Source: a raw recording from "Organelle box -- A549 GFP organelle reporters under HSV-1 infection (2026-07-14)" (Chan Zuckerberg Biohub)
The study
Live A549 human lung adenocarcinoma cells, each well carrying one GFP-tagged organelle marker, are left uninfected or infected with mCherry-tagged herpes simplex virus 1 (HSV-1) at MOI 3 and imaged on a spinning-disk confocal.

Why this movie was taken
It is one of 32 infected fields with this marker (wells C2, D2), alongside 18 uninfected fields (A2, B2), collected to compare organelle reporters with and without virus; it was not chosen for what it shows. Top left: GFP, labelled EDC4 (P-bodies), but the name is doubtful: the pattern matches ATG101 (autophagosome formation sites) on other plates, so lines may have been swapped. Top right: label-free phase, one plane. Bottom left: viral mCherry, which reports infected cells, one plane. Bottom right: Hoechst (DNA), one plane. Seven frames, every 3 h from 0 to 18 h after virus addition; 0.351 µm per pixel. GFP is a maximum projection that may not span the full cell depth. Fluorescence is shown at gamma 0.7 with fixed contrast and can saturate; bleaching, drift and focus are uncorrected. Cells can move, divide or detach unseen between frames.

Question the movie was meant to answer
Do the GFP marker's pattern, cell shape, nuclear DNA and viral signal change over 18 h after virus addition, and how do they differ between cells?

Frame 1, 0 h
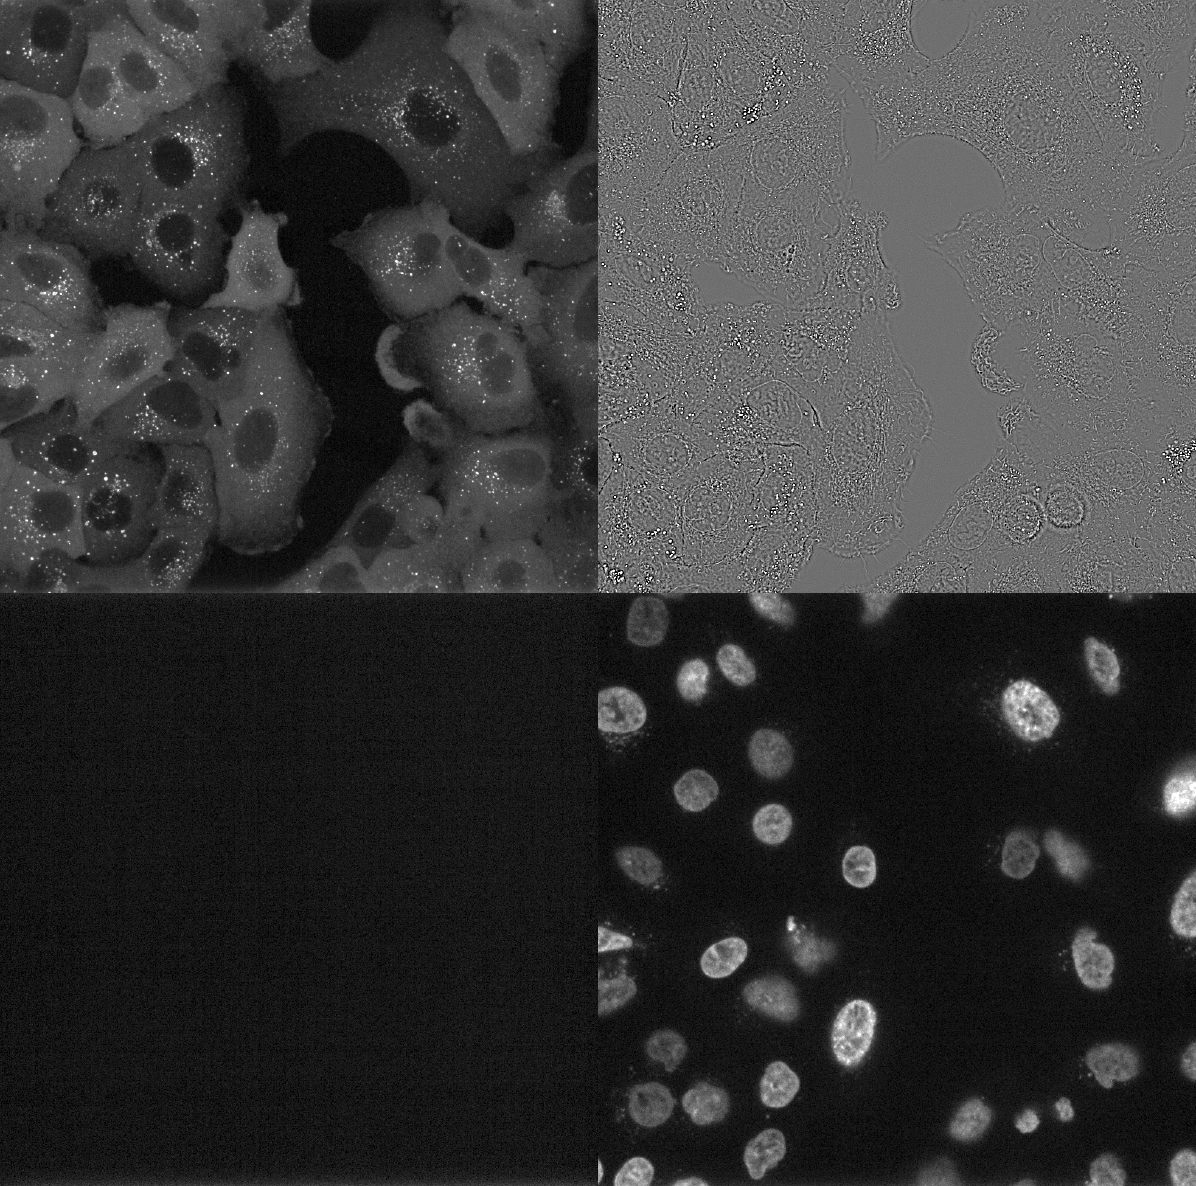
These are A549 lung epithelial cells at the moment HSV-1 is added, and they still look like a working, uninfected monolayer. Most lie flat and spread, with thin margins bordering a cell-free gap. Their nuclei are mostly smooth ovals with textured chromatin and dark regions that are probably nucleoli. Two adjacent rounded cells holding small, compact DNA are probably daughters finishing mitosis, though dying cells could look similar.

The GFP-tagged protein sits in a diffuse cytoplasmic pool, largely kept out of nuclei, and in puncta often gathered beside the nucleus. Puncta number and diffuse level already vary widely between cells, so each cell needs its own baseline. If the tag is EDC4, the puncta are P-bodies, condensates of mRNA-decapping machinery; if it is ATG101, they are sites where the ULK1 complex starts autophagosomes. This frame cannot decide between them.

In other work, HSV-1 delivers its genome to the nucleus, expresses genes in a cascade, builds replication compartments that push host chromatin aside, degrades mRNA through vhs and blocks autophagy through ICP34.5. The experiment asks whether the puncta respond. No cell shows viral mCherry above background, as expected before viral gene expression, so we cannot yet tell which cells will become infected.

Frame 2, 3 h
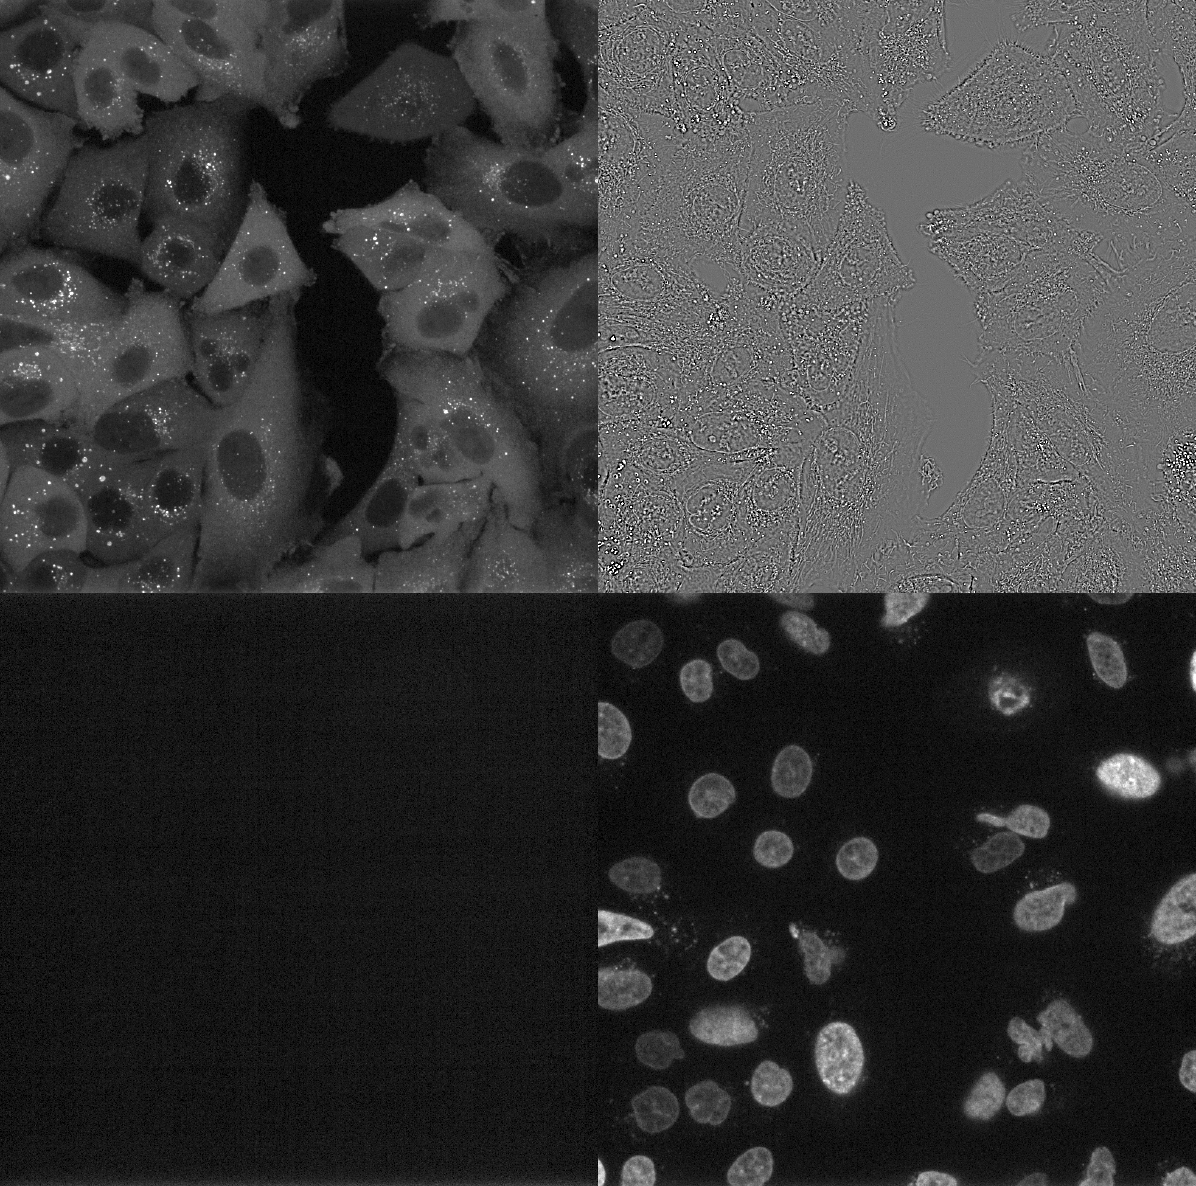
HSV-1 is only just becoming visible, and in one cell. The large cell beside the upper gap carries a very faint diffuse mCherry signal, about 12% above its surroundings and absent at 0 h; no other cell clearly rises above background. Viral proteins must first accumulate, so silence elsewhere does not mean uninfected. Reporter onset can differ by more than 3 h between cells given virus together (PMC5671993).

That same cell has drawn in to a smaller polygon. Its nucleus measures about 16 µm in the imaged plane, against 23 µm before, its DNA is an irregular ring, and GFP no longer outlines a dark nucleus. Early infection is the simplest reading, given the mCherry. Prometaphase, with the nuclear envelope broken down, remains possible, and a thicker cell would also hide the dark nucleus.

Ordinary epithelial behaviour dominates elsewhere. Cells on both sides of the gap migrate, most nuclei keep textured chromatin, and the compact rounded pair has been replaced by flattened cells with larger nuclei, supporting daughters leaving mitosis, although tracking is imperfect.

GFP puncta persist with the same cell-to-cell variation. Lobed nuclei, some already present at 0 h, probably reflect mechanical strain or pre-existing abnormality.

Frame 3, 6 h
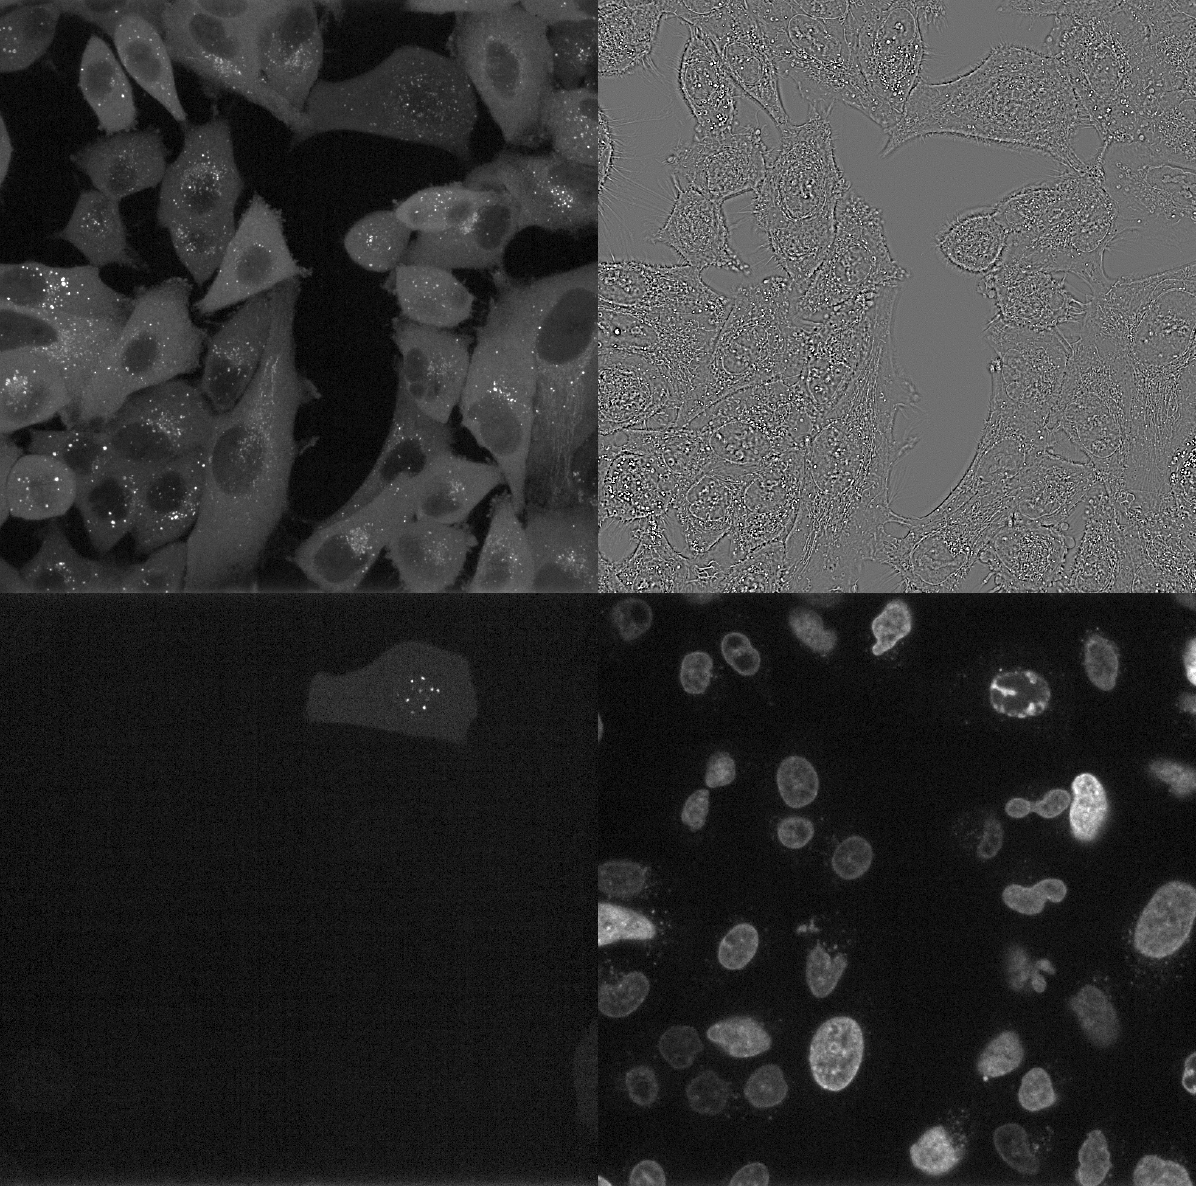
HSV-1 has now passed to productive gene expression, but very unevenly. The cell beside the upper gap is clearly mCherry-positive: diffuse signal fills it and bright foci lie over its nucleus. Its host DNA has been pushed into clumps along the nuclear rim, leaving a cleared interior, as expected when viral replication compartments expand. The foci may be viral protein gathering at nuclear assembly sites, but the mCherry fusion is unspecified. A rounded cell at lower left and one at the right edge show faint mCherry, suggesting they are following; the latter's nucleus also has dark cavities.

In the central-left group, one nucleus has been replaced by two of about half its DNA signal, each in its own cell body joined at a narrow contact. This is probably a division completed since 3 h, so the cell cycle has not stopped everywhere.

Many mCherry-negative cells have narrowed or pulled apart, and cell cover has fallen from about 86% to 74% of the field. Three uninfected fields gained cover over the same hours, so early infection or inoculum stress is likelier than ordinary migration. The brightest infected cell keeps its many small GFP puncta and dim pool, so no puncta response is established.

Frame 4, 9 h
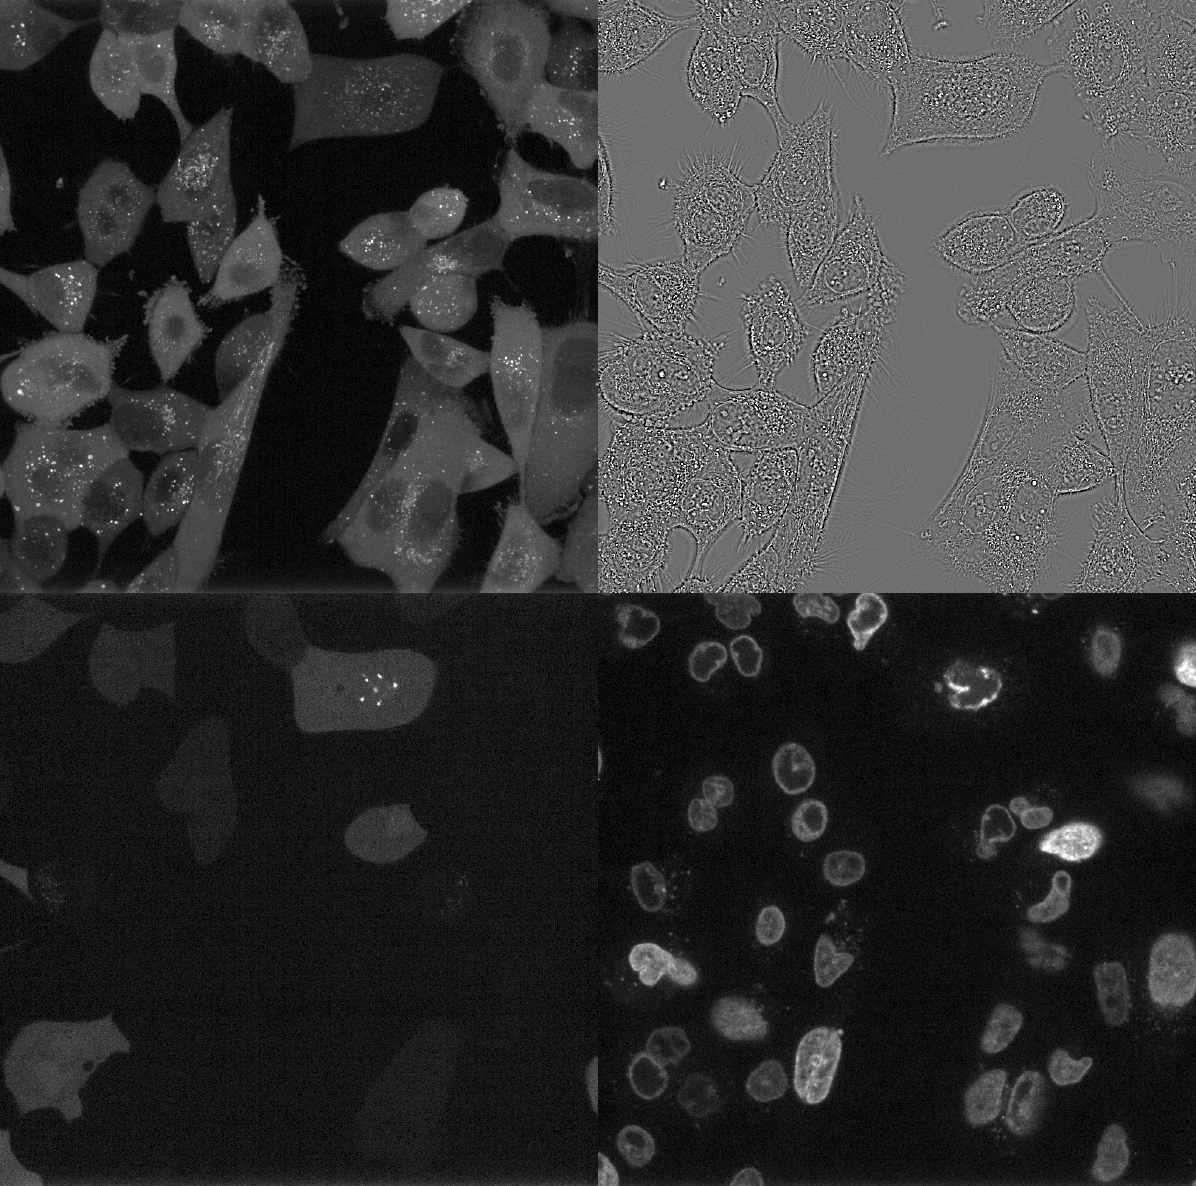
HSV-1 expression has spread from a few cells to many. Because the newly positive cells are scattered and appear within one interval, they probably entered infection at 0 h and ran later, rather than catching virus from the first cell.

Their nuclei support this. In the adjoining pair near the upper-left edge, the cell protruding into the gap and two faint cells left of it, DNA has retreated to a rim around a darker interior, while most mCherry-negative nuclei stay textured. Viral replication compartments are probably displacing chromatin, before strong reporter. The large lower cell, with two nuclei, is just becoming positive. The first cell has brightened, with larger foci and host DNA still clumped at its rim.

The two presumed daughters in the central-left group, separate at 6 h and still mCherry-negative, now appear as one cell with two nuclei. Failed abscission is a likely cause; fusion or tight overlap could look the same.

Retraction continues in positive and negative cells, and cover falls to about 60% while uninfected fields keep gaining. GFP puncta persist, but nuclei no longer stand out as dark: the median nuclear-to-surrounding GFP ratio is about 0.75, from 0.55 at 0 h, while uninfected fields stay near 0.5. Thicker, retracted cells could cause this, so it need not be nuclear entry.

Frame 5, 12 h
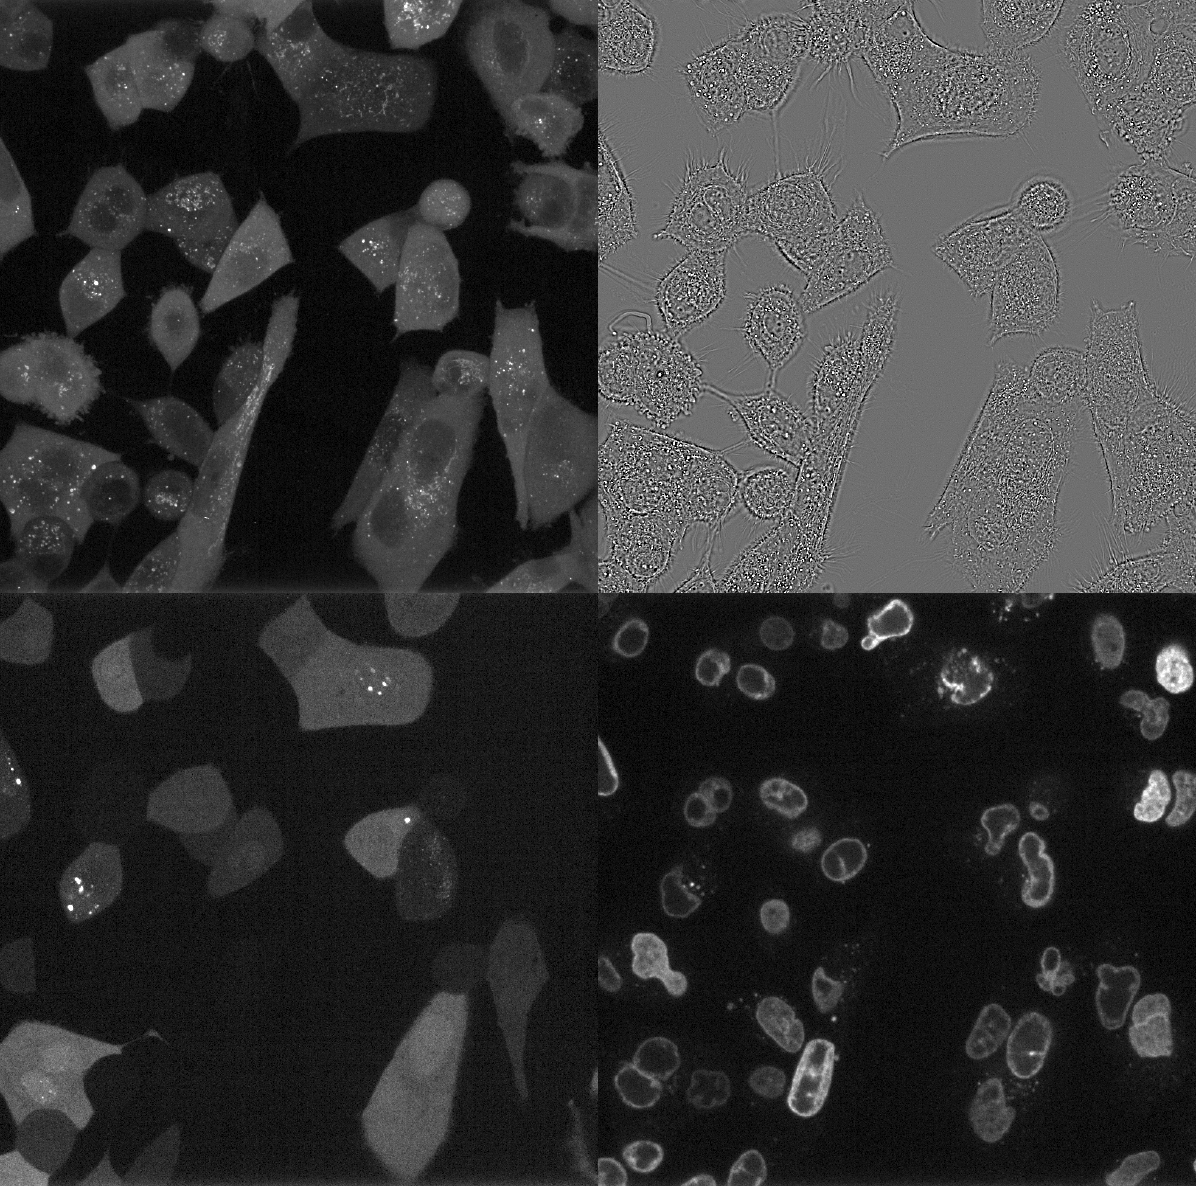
HSV-1 expression is now widespread, with cells at different stages side by side. In the central-left group, a nucleus that was textured and mCherry-negative at 9 h has enlarged, its DNA pressed into a rim with one inner strand as reporter appears. A lower cell of that group has gained several large mCherry foci beside its rimmed nucleus, probably viral assemblies. The large lower cell turned strongly positive; one of its nuclei shows a chromatin rim, while the other remains textured. This fits replication compartments displacing chromatin. The first cell's DNA keeps its clumped rim, grainier on one side, which a slightly different focal plane could explain.

The upper-left pair differs in mCherry across a sharp border, so these remain separate cells. The two nuclei at lower left still share one signal and could be fused or binucleate. Two weakly positive cells beside the gap have rounded, probably losing adhesion, though some negative cells round too.

The GFP marker is changing shape in some infected cells. Beside the nucleus of the first cell it forms a branched strand about 12 µm long, and curved strands appear in the large lower cell and one rounded cell. Two other infected fields show similar loops at this time and three uninfected fields do not, by eye. Puncta persist everywhere.

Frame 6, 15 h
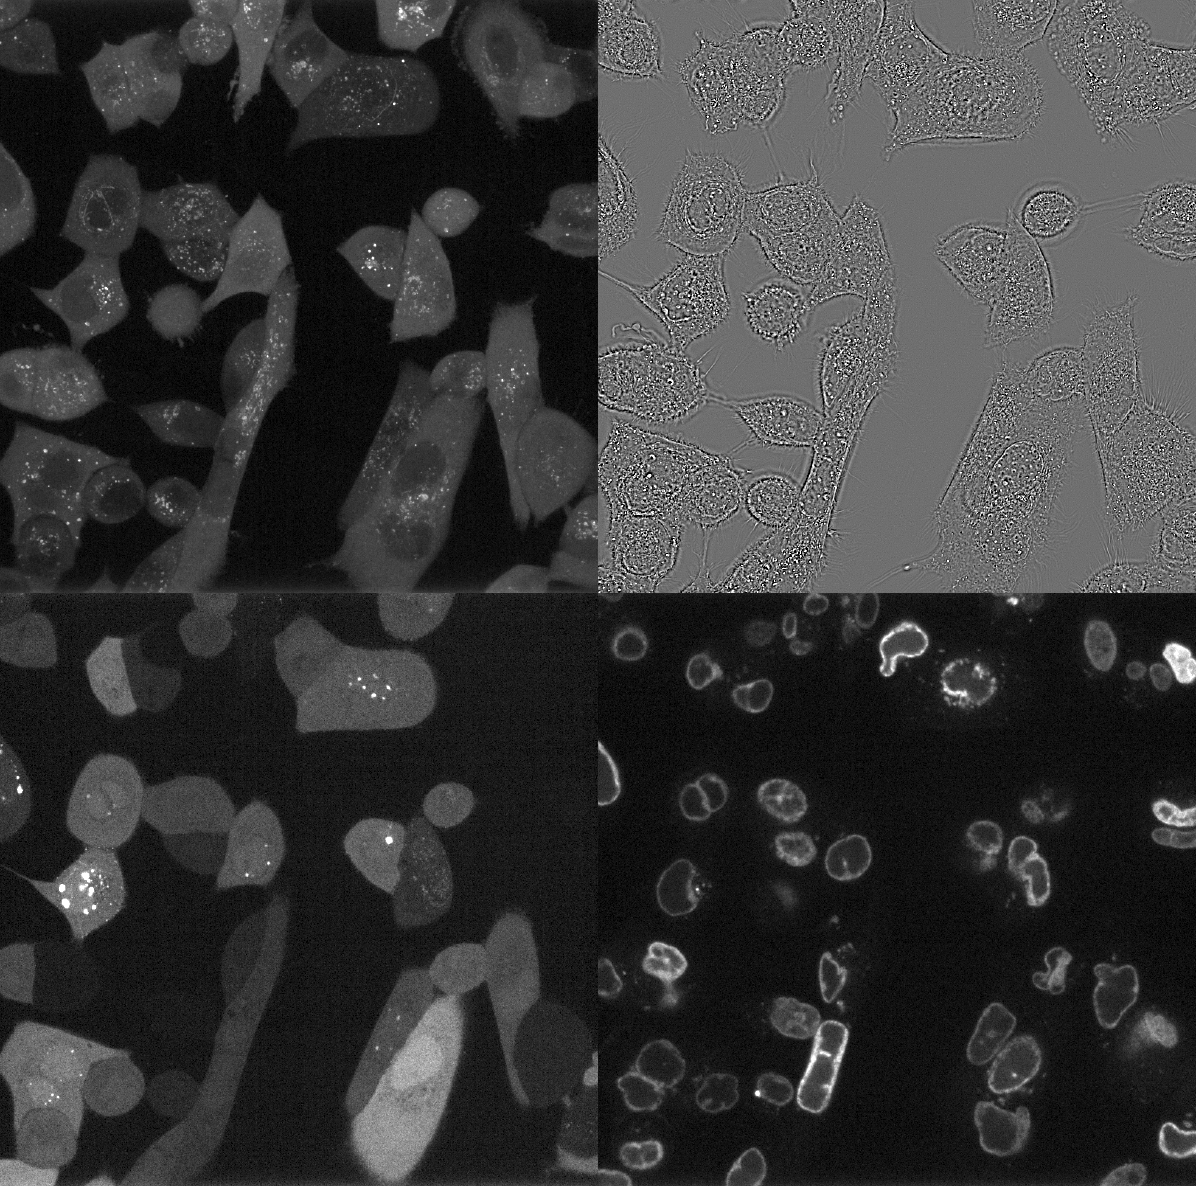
HSV-1 expression continues to spread and deepen. Chromatin displacement again precedes strong reporter: the long spindle cell and the upper, binucleate cell of the central-left group already had rimmed DNA at 12 h, when mCherry was at or barely above background, and only now show clear signal. The spiky cell at the left margin is earlier still; its solid, dumbbell-shaped DNA has opened into dark cavities while mCherry is barely detectable. These could be slow first-round infections or secondary spread.

In strongly positive cells, the viral protein's distribution differs. The lower central-left cell's large foci over and beside its nucleus have multiplied as its diffuse signal more than tripled, while the large lower cell brightens throughout and most strongly over one nucleus. Its other nucleus has changed from textured to rimmed, so that cell appears binucleate.

GFP puncta persist, and thin curved GFP lines now run about 12 µm along the nuclei of the upper central-left cell. The first cell shares them: a smooth arc, nearly 20 µm long, passes beside its nucleus where branched strands lay at 12 h. Marker on the nuclear envelope or on adjacent membrane could produce this, but no membrane label tests it. A still-negative cell also rounds up, so rounding remains nonspecific.

